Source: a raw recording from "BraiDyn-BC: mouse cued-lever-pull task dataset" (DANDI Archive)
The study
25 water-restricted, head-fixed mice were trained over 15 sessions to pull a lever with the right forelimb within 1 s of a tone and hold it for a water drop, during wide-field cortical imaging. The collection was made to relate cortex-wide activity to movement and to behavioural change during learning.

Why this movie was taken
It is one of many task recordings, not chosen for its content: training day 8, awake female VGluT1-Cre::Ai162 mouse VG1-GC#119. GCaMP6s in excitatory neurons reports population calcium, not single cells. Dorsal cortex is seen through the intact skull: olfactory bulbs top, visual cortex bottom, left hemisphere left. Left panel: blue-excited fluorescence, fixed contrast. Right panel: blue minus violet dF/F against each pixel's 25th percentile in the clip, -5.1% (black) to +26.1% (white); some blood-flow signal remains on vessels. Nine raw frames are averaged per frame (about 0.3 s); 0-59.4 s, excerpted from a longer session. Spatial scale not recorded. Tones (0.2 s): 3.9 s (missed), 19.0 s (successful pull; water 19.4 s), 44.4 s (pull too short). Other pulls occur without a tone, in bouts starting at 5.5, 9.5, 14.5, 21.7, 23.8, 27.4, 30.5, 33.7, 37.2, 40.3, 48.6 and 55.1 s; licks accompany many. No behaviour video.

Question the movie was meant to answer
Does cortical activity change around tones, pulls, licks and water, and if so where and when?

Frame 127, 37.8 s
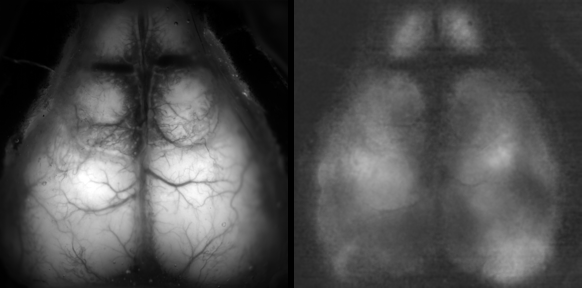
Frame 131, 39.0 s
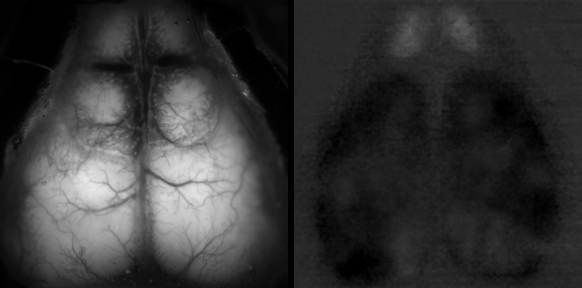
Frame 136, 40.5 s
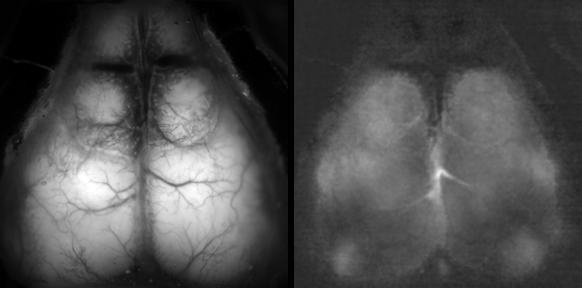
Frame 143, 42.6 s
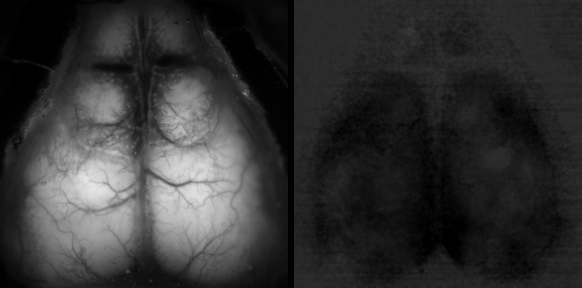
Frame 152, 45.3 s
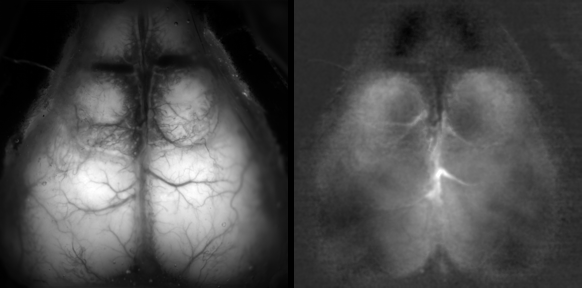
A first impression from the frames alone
A visual burst hollows into a ring within about 0.3 s while the mouse is still. Visual populations are intensely active at 43.8 s. At 44.1 s activity forms a rim around a dimmer centre, strong on the left and fainter on the right, and a left rim remains at 44.4 s, as noted. No pull or lick is recorded and body movement is low. The centre falls faster than GCaMP6s clearance predicts, and delayed blood inflow should be too slow to cause so quick a drop. Activity may travel outward across the retinotopic map, or primary visual cortex may stop while surrounding higher visual areas continue. An eye movement, blink or light change could trigger either. The notes mention the rim but do not explain its shape.

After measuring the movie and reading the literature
Visual bursts leave a ring, partly from display
In one mouse, short bursts in both visual areas are brighter at the outer edge than in the middle from the first frame; in two of three bursts the inner side then outlasts the middle and nearly closes a ring, while the saturated display exaggerates the change on the left.

What cannot be tested comes first. There is no eye video, native-rate data or area map, so neither trigger nor true direction of spread is known. A fixed-map account also failed: two frames after the peak the pattern no longer resembles it (-0.07 left, -0.50 right), and the 13.5 s burst changes shape within one frame (0.14).

What is seen: at 43.8 s, 2.7 s after the last lick contact and in a low-movement bin, both visual areas burst. The lateral and posterior edge is brighter than the middle already in this frame. That holds in 3 of 3 sharp bursts (13.5, 18.9, 43.8 s) and on both sides, and this outer contrast falls by the next frame in all three. Thus the outer rim does not form by hollowing. On the left at 43.8 s, 30-32% of the visual region is clipped white in the corrected panel. Clipping the blue signal similarly changes a falling lateral contrast of 7.5, 5.3, 2.9% into 4.6, 5.3, 2.9%.

But display is not everything. The right side has no clipping, and its mean rim contrast changes sign, from -3.3 to -0.3 to +1.7%. The medial side does this: -8.8 to +5.1% in 0.6 s, against an ordinary frame-to-frame variation of 1.65%. Left medial cortex retains 0.93 of its rise after 0.3 s, the centre 0.49, the outer rim 0.54-0.57. This closing is seen at 43.8 and 13.5 s, not at 18.9 s, so 2 of 3 bursts. It supports part of the first reader's second idea: the middle falls while medial surround continues. Fast decay itself is not special, since a frontal burst fades to 0.57.

Could processing have made it? The arc is in uncorrected blue, and reconstructed violet has no ring where unclipped. Correction does not remove the right-side sign change. The centre is the brighter part in slow activations, which argues against a fixed dim spot. Edge motion was raised at 43.8 and 18.9 s but low at 13.5 s. Nine-frame averaging hides anything faster than 0.3 s, and a one-minute excerpt gives only three events. The 18.9 s bin includes a tone.

No clear equivalent was found in 5 other movies: two of this mouse measured, three other mice by eye. Template correlation alone reached 0.81 there without an arc, and frame 123 here matched on the right at 0.80, so correlation is weak evidence.

The nearest opened paper models visual-cortex epileptiform events as standing waves (PMC5550430). Saccade input to mouse V1 is only a lead. The source passages read do not mention the pattern. What remains is a small, single-mouse case of arc-shaped onset and medial persistence.

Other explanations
1. Display clipping alone: about 5%. It explains the left lateral part, but the unclipped right also develops a medial rim.
2. V1 falls while medial higher visual/retrosplenial areas continue: this is the part of the first reader's idea that survives, about 60%. For: medial ratio 0.93, right sector 180 from -8.8 to +5.1%. Against: outer rim decays nearly as fast as centre; absent in burst 64. Borders not mapped.
3. Outward travelling wave over the retinotopic map: about 10%. Medial closing is compatible; against, lateral/posterior rim is already brightest at peak. Travel within 0.3 s untestable.
4. Blood-flow or correction artefact: about 4%. Blue alone shows it, correction does not remove it, violet has no ring; haemodynamics may deepen the undershoot.
5. Motion: about 3%. Raised at 147 and 64, but 46 has a similar map with low motion. Frame 16, high in motion, has a weak map match (0.65).
6. Fixed dim spot or vessel: about 3%. In slow activations the centre exceeds the rim.
7. Light flash or leak: about 10%. Darkness, light shield, none logged.
8. Interictal-like event: about 10%. Brief, bilateral, >10%; but 3/min against 0.1-0.5 Hz, seen mostly anterolaterally there; source reports none. Width not measurable at 0.3 s.
9. Tone response: possible for burst 64 only (bin 18.9-19.2 s includes the 19.0 s tone); 46 and 147 precede any tone.

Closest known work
Nearest opened: PMC5550430, visual-cortex events described as standing waves, one map times one time course, with V1 and homotopic LM peaks. Same: brief event near-separable at onset. Differs: picrotoxin-induced, focal; here spontaneous, bilateral, arc-shaped, with later medial persistence.
PMC6510533 (opened): bilateral ongoing activity, stronger near midline, less bilateral in monocular V1. Same: spontaneous bilateral activity. Differs: correlation strength, not a burst shape; whether our centre is monocular V1 is untested.
PMC9534749 (opened): saccades drive mouse V1 without retinal input, 3.1 per minute. Differs: units, no mesoscale map; a lead only.
PMC5604087 (opened): epileptiform events in GCaMP lines; rate and usual site differ.
PMC9653484 (not opened): occipital and retrosplenial activation in REM sleep.
PMC5218535 (not opened): mouse retinotopic maps.
Left as new, if anything: the arc-shaped onset and medial closing, in 2 of 3 bursts of one mouse.

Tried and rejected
First draft's claim that hollowing is only display saturation: rejected by a check, since the unclipped right and unclipped left blue also gain mean contrast. The earlier contrast figures used the brightest point per sector without subtracting the pre-burst frame; a check replaces them. Purely fixed map: rejected. Fixed rim points in corrected data also gained contrast on the unclipped right, 3.0 to 4.2%. Mean contrast rises peak to next frame in 6 of 6 burst-hemispheres, but in burst 64 this is only a negative contrast decaying.
Phase correlation found no drift but missed what edge regression found. Violet ring not found. Other movies: same-mouse rec_16130745 frame 94 correlates 0.70 but has rim above centre in 1/12 left sectors; its frame 81 has 8/12 left but is a sustained broad left activation, r 0.56; rec_16130740 frames 81 and 107 correlate 0.81 and 0.74 with rim above centre in 3/12 and 2/12. Template correlation alone is therefore not specific. Other mice by eye could miss weak cases.
Needed, could not run: native frame rate, raw violet, retinotopy or atlas, eye video, rest of session. Eight searches found no such shape.

